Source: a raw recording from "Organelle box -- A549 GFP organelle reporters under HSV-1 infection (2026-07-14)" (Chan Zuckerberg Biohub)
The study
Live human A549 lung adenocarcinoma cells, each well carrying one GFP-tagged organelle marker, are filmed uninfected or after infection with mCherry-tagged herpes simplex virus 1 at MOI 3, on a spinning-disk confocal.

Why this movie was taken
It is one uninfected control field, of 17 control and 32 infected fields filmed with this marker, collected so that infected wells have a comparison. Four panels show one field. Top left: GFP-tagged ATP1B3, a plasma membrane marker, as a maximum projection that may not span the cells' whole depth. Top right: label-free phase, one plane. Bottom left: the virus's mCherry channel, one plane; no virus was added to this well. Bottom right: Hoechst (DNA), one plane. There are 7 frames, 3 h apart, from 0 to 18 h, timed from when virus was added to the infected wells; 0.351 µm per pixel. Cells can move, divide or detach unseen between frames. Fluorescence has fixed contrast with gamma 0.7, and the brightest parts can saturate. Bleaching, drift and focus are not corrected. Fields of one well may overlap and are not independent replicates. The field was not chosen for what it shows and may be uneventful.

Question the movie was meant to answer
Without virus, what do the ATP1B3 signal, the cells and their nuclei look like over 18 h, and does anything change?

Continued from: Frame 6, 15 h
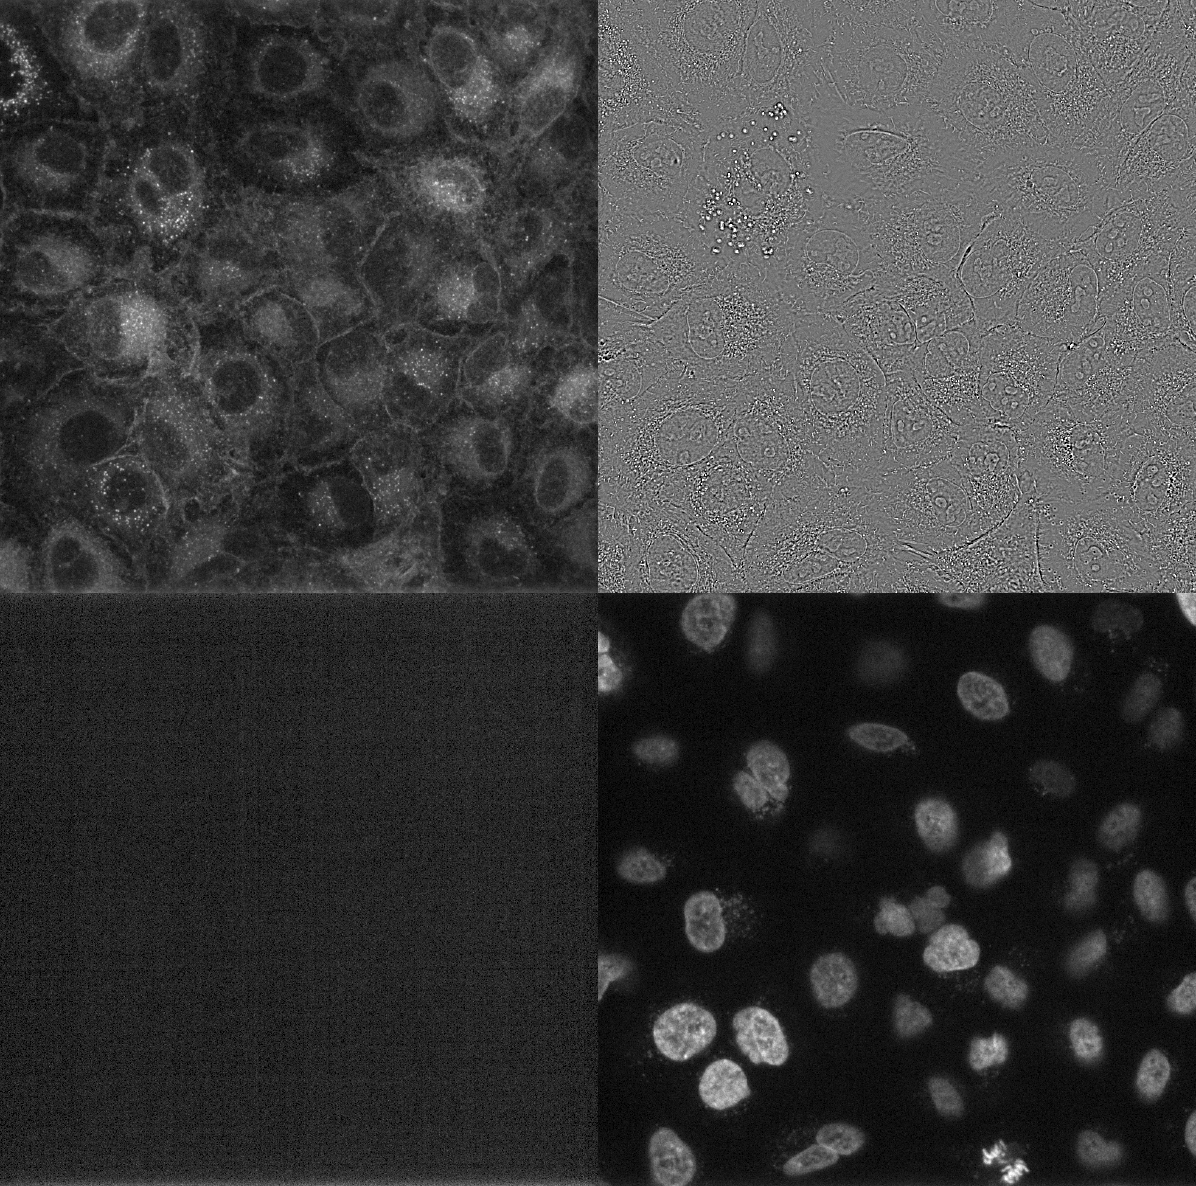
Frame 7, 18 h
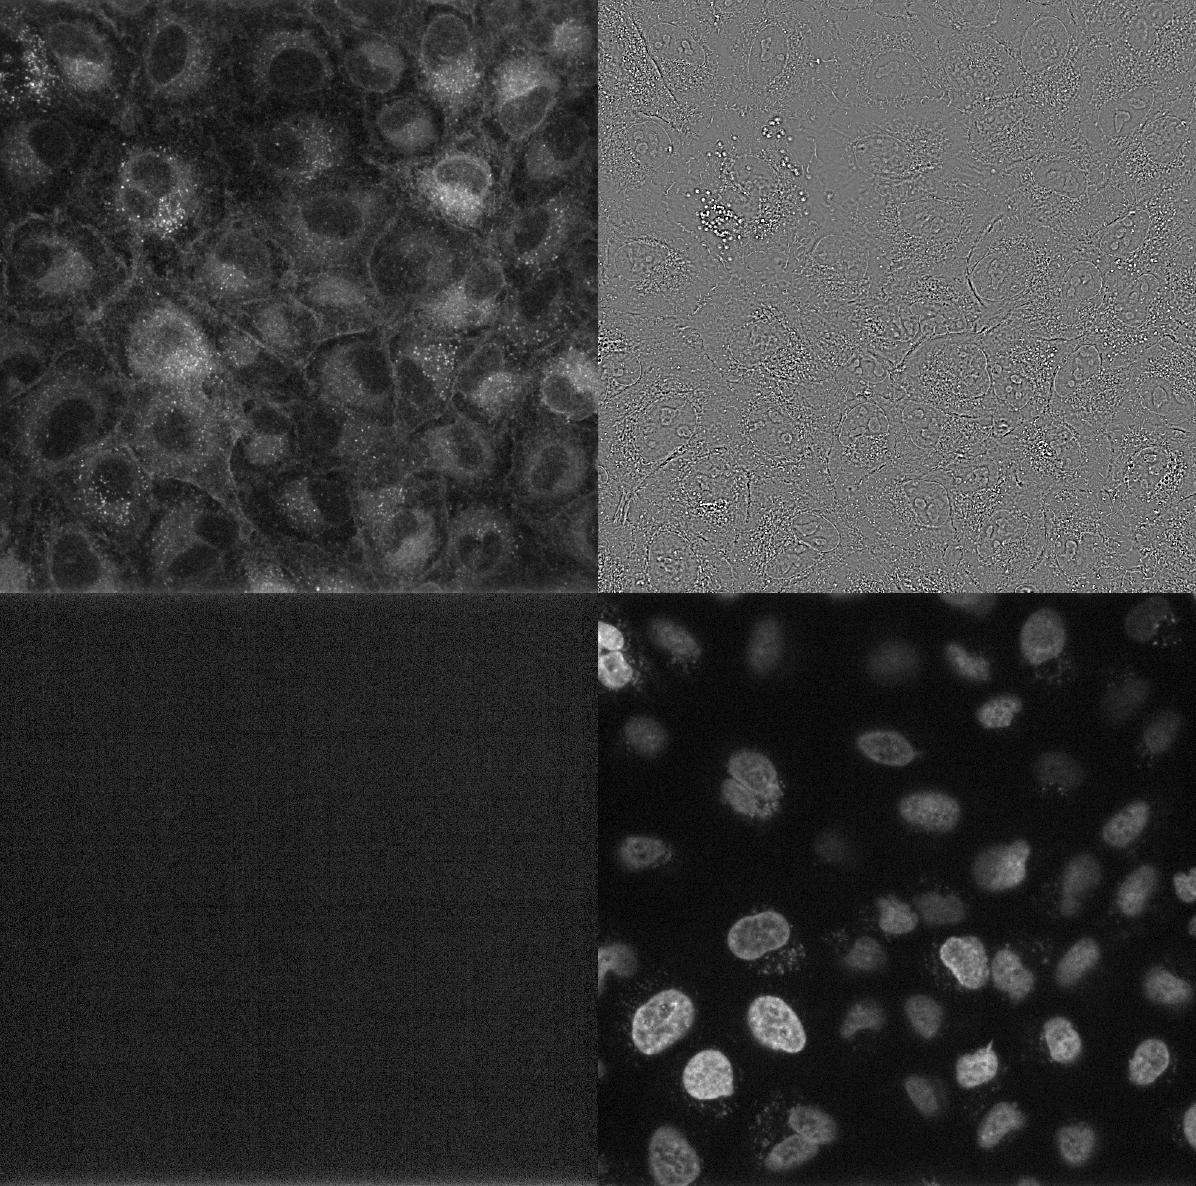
The uninfected sheet keeps dividing to the end, and no nucleus now looks mitotic. Near the centre and toward the upper right, single interphase nuclei have each probably been replaced by two smaller ones about 20–23 µm apart, suggesting that two cells completed mitosis unseen within 3 h. At the right edge, two small lobed nuclei replace one oval nucleus, probably a third division, though the field edge cuts it off. The lower-edge mitotic cell has left a decondensed, elongated nucleus, probably one daughter; the other may lie at or beyond the edge.

One nucleus of the central pair has become smoother while its sister stays lobed, so post-mitotic remodelling continues unevenly. Another small nucleus carries a thin spike, perhaps a stretched chromatin-bridge remnant or a local envelope distortion.

The left-hand cell with bright ATP1B3 shifts its nucleus about 19 µm, bringing the ATP1B3 pool and Hoechst specks with it. The multilobed cell persists and its granules regroup. Over 18 h, this baseline is growth, migration and crowding, with no clear cell death and mCherry at background. ATP1B3 still marks borders and perinuclear puncta, but is about a third dimmer than at 0 h.

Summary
In this uninfected A549 sheet, proliferation and migration turn a gapped layer into a crowded one. ATP1B3, the β3 subunit of the Na⁺/K⁺-ATPase, marks contacts, ruffled edges and puncta at 0 h. Probably it reports pumps at the surface and in transit through endosomes, lysosomes or the Golgi. Cells spread over most gaps by 6 h (about 10% to 1% of the field). Division recurs: a late anaphase or telophase at 3 h has probably become two apposed nuclei by 6 h. By 9 h one upper nucleus has probably become two, and a left-edge cell holds a metaphase plate, tethered by retraction fibres. Probable daughters flank that site, about 39 µm apart, at 12 h, when several other cells divide. A lower-edge cell holds clumped mitotic chromatin at 15 h, and no nucleus looks mitotic at 18 h, although more new pairs have appeared. Visible nuclei rise from just under 40 to the high 40s, although focus and traffic across the field edge also affect this. No clear death appears.

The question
The movie answers partly. Cells and nuclei are clear: the sheet closes its gaps (0 to 6 h), divides in every interval from 3 h and ends denser with smaller daughter nuclei (18 h), while mCherry stays at background. Three other uninfected fields also fill gaps and gain nuclei. ATP1B3 is less clear. It keeps borders and puncta but dims by about a quarter by 6 h and a third by 18 h, both around nuclei and away from them, and somewhat more away. Juxtanuclear pools thus stand out relatively, without brightening. The other uninfected fields dim 13–33% by 6 h, so the early dimming needs no virus, but their juxtanuclear contrast does not change consistently. Loss of ruffles, crowding or real redistribution could contribute; so could bleaching, focus or projection depth. Mitotic rounding, retraction fibres and juxtanuclear ATP1B3 therefore occur without virus. In one infected field compared, cells instead retract and round while mCherry rises.

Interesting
1. The multilobed cell survives all 18 h without visible division. Its three lobes and deep clefts are present from 0 h, while refractile granules multiply (6 h), surround its nucleus (9 h), disperse (15 h) and regroup (18 h). It may be polyploid or multinucleate after failed cytokinesis, with lipid droplet or vacuole stress. Persistence is fairly certain; cause is not, and focus may affect the granules. Lamin, BODIPY and LAMP1 staining, with DNA content, would test this.

2. In the bright left-hand cell, the ATP1B3 pool and Hoechst specks move around the nucleus together: to its opposite side by 6 h, round again by 9 h, and to another side by 15 h. Endolysosomes may cluster around a repositioning centrosome. Co-movement is moderately certain; identity is a guess. LAMP1, GM130 and pericentrin imaging, with nocodazole, would test it.

3. Some post-mitotic nuclei stay lobed: one central daughter does so from 12 to 18 h, and another small nucleus bears a spike at 18 h. Lobed paired nuclei also appear in another uninfected field at 18 h. Chromosome missegregation, incomplete nuclear reassembly or Hoechst phototoxicity could explain this. Shape is clear, cause uncertain. Fast H2B and lamin imaging without Hoechst, at lower light dose, would separate these.

